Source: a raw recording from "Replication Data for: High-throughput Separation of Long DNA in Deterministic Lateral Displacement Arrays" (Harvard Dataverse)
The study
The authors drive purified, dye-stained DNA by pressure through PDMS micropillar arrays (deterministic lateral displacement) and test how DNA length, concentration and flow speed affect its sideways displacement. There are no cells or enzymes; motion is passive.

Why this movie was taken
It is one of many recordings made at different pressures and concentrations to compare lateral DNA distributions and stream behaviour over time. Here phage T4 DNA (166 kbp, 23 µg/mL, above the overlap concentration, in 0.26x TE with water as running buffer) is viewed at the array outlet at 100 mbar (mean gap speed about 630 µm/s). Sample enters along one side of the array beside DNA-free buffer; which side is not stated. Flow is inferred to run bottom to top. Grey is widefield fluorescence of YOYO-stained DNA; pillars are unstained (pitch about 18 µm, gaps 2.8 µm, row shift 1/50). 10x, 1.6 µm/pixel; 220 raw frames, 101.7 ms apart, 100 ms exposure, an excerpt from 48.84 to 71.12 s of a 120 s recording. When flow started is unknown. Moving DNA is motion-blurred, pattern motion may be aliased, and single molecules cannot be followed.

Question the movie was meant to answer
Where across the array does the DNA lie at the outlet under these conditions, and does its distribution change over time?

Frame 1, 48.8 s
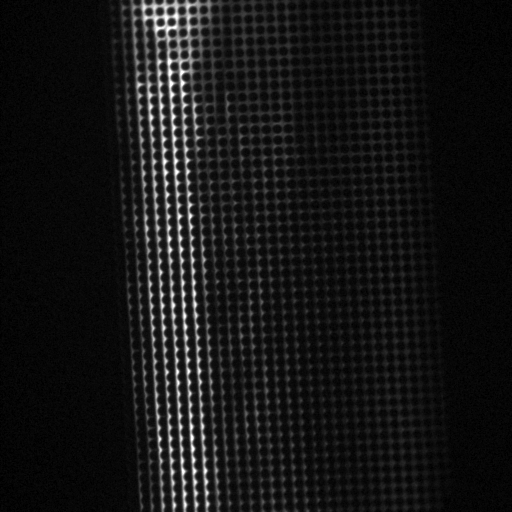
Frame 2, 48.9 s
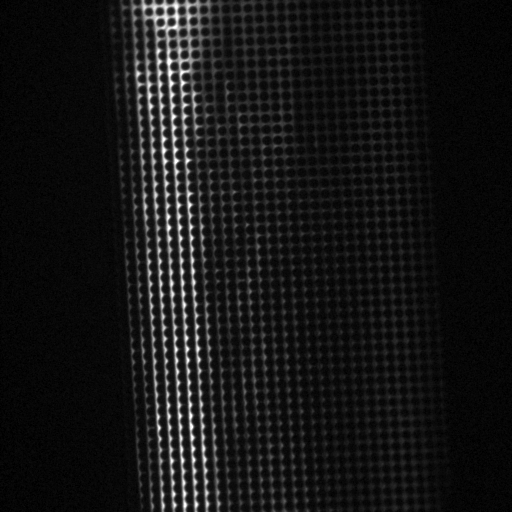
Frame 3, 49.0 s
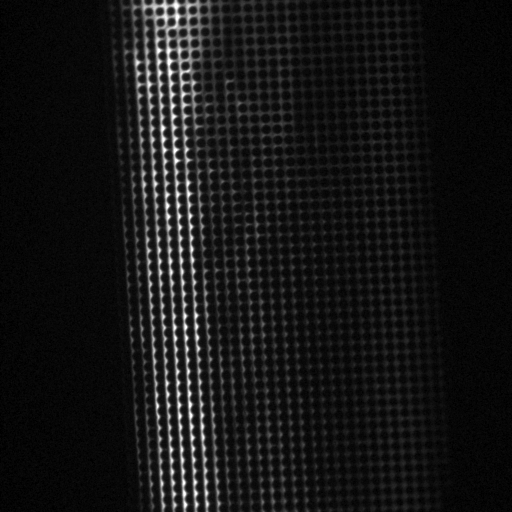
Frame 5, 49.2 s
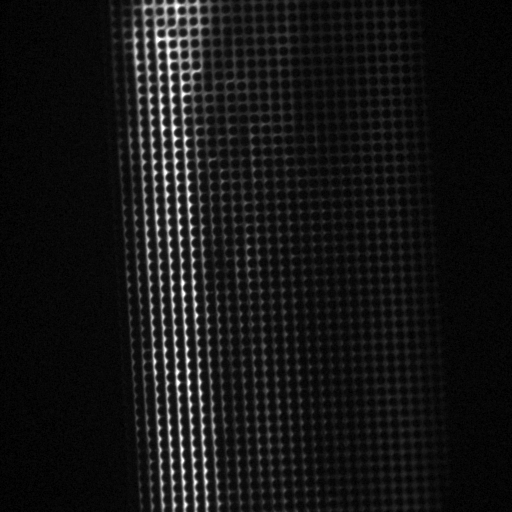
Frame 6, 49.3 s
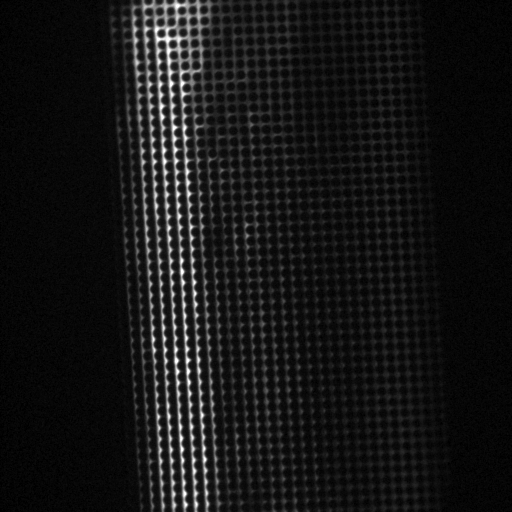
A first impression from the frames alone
The start of filling does not follow DNA concentration: dense wall lanes fill last, dimmer columns earlier. Seen: throughout, the lanes nearest the wall stay streak-like closest to the outlet, the dense stream's inner edge fills farther upstream, the moderately dim patch fills farther upstream still, and the very dim far columns look like a filled grid over most of the view. If concentration alone raised the elastic instability, the densest lanes should fill first. Inference: depletion of DNA from the spaces between pillars may be the concentrated, ordered state, which breaks down first where concentration or viscosity changes sideways, so the stream's inner interface would seed disorder. A simpler view is that dilute DNA enters every space and dense DNA is excluded until it has travelled far enough. Note 6 mentions that the dimmer patch fills farther upstream, but the full lateral ordering is not explained.

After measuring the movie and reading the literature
Dense DNA fills pillar spaces last, near outlet
Where DNA is dense, the sheltered spaces between pillars stay empty until close to the outlet while dim regions are filled farther upstream, but brightness alone does not explain this and the proposed trigger at the edge of the DNA stream is not supported.

Several tests this claim needs cannot be run: no movie has uniform DNA across the width, velocity was not measured, DNA length by column is unknown, and the array end is out of view. Cause is therefore inferred.

What is seen: long DNA pumped through pillars can leave the sheltered space between one pillar and the next empty. In this movie the densest lanes keep those spaces empty longest. With a fitted lattice, the space-to-lane ratio first stays above 0.6 at row 42 for x175, 119 for x197, 204 for x219 and about 245 for x241-285; wall columns never fill in view and far columns are filled over nearly all of it. Over 29 columns, onset against lane brightness gives rho -0.87. Single frames show the same order. The far grid is real fluorescence, though stray light may inflate dim columns beside the stream.

It repeats clearly in 1 of 4 other movies (20 mbar), and on one side of the stream in another (1000 mbar); it is absent or unmeasurable in two.

Brightness alone does not explain it. At 1000 mbar, among columns of equal lane brightness, 7 of 7 left of the stream have ratios of 0.20-0.23 and 8 of 8 to the right have 0.55-1.00. The right is the undisplaced side (inferred), and probably carries short fragments, dye or dilute DNA that form no dead zones. That composition is untested.

The proposed trigger, disorder at the stream's inner edge, is not supported. Steeper columns fill later, and onset is hardly linked to upstream brightness or neighbouring columns in time. Between 20 and 100 mbar the edge moves about 3.4 columns. At threshold 0.6, 7 of 10 columns keep their onset within two rows, against 3 of 10 if the boundary moved with the edge. This is threshold-dependent: only 3, 2 and 4 of 10 at 0.4, 0.5 and 0.8. A wall landmark shows the views match within about a row, but automatic registration was inconclusive. So a boundary fixed in the device is not established, and some concentration effect remains. At 1000 mbar onset retreats to the outlet, so speed matters.

Near the outlet at 100 mbar the stream edge shifts 1.7 columns and summed brightness rises from 2.9 to 4.1, consistent with slower or sideways flow, but also with filling itself.

The nearest paper opened, PMC10603618, already reports stable DNA-depleted dead zones that later collapse in waves. The source paper calls this condition stable and does not describe the spaces in the text read. What is left is the lateral order of filling in a graded stream, a modest new case.

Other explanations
(a) Disorder seeded at the stream's inner interface (first reader): the decisive uniform-DNA test cannot be run. Indirect tests go against it: steeper columns fill later (rho with |gradient| -0.82, relative gradient -0.45); frame-by-frame onset is hardly linked to upstream brightness (8 columns, lag-0 rho -0.28 to 0.19) or to neighbouring columns (r -0.14 to 0.28); the boundary does not simply move with the edge. About 10%.
(b) Concentration alone (dilute fills, dense is excluded): fits the main (-0.87) and 20 mbar (-0.79) movies and a residual shift between them (rho -0.72, confounded with x), but fails the matched-brightness columns at 1000 mbar (7 and 8 columns). About 15%.
(c) Denser DNA fills earlier: contradicted in 2 of 2 lower-pressure movies. About 3%.
(d) Scattered or out-of-focus light: rejected for the far columns, but it can raise F in dim columns beside the stream (x218: F 0.28, dv/dl -0.02). At 20 mbar far-column dv/dl is only 0.17-0.35, so independent filling there is less sure. About 7% for the pattern as a whole.
(e) Stuck DNA or partial blockage near the outlet altering flow: not excluded.

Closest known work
Nearest: PMC10603618 (opened, passages). Concentrated DNA in pillar arrays first forms stable dead zones depleted of DNA, then vortices, then waves with abrupt accumulation in the vortices; similar for circular pillars. Differs: triangular pillars; no fill position against local concentration in the passages read.
PMC10893274 (opened, passages): quadratic arrays show dark low-DNA regions in gaps along the flow, with accumulation and shedding; one semi-dilute lambda DNA concentration; cites dead-zone washing by Kawale.
PMC6412290 (opened, passages): co-flowing streams of unlike polymer content fluctuate at their interfaces; no pillars.
PMC5827740 and PMC11506467: seen in search only, not opened.
Left as new: only the side-to-side order of filling within a laterally graded DNA stream.

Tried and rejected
Interface seeding by gradient and by frame-to-frame coupling: no support. Far-grid scatter in the main movie: rejected. The within-column F against lane correlation at 1000 mbar (to -0.93) is partly arithmetic, since the space signal hardly changes there (dv/dl 0.00-0.04), and was not used. View registration: by eye, a step in the right wall lies near y 490-500 in all four high-concentration movies, so 20 and 100 mbar agree within about a row and 1000 mbar is shifted right and slightly down; automatic registration on pillar offsets was inconclusive (best r 0.16 for 20 mbar, at 3 columns and 2 rows). An exact match at threshold 0.6 (r 0.99 across columns) looked stronger than it was, because other thresholds agree less well. Dilute movie: first lattice invalid (78% fit); after refitting, space/junction ratio 0.39-0.82 at the top, 0.11-0.37 at y200-260, 0.22-0.44 at the bottom, with stationary bars that may be stuck DNA. Convergence of both sides to mid-array was not shown; the far peak also drifts right.
Raw-data handling: averaging did not create the order, which is visible in single frames; gamma was inverted; 100 ms exposure blurs motion, so F is a time average and dead-zone dynamics cannot be seen; the 22 s excerpt cannot show start-up history.

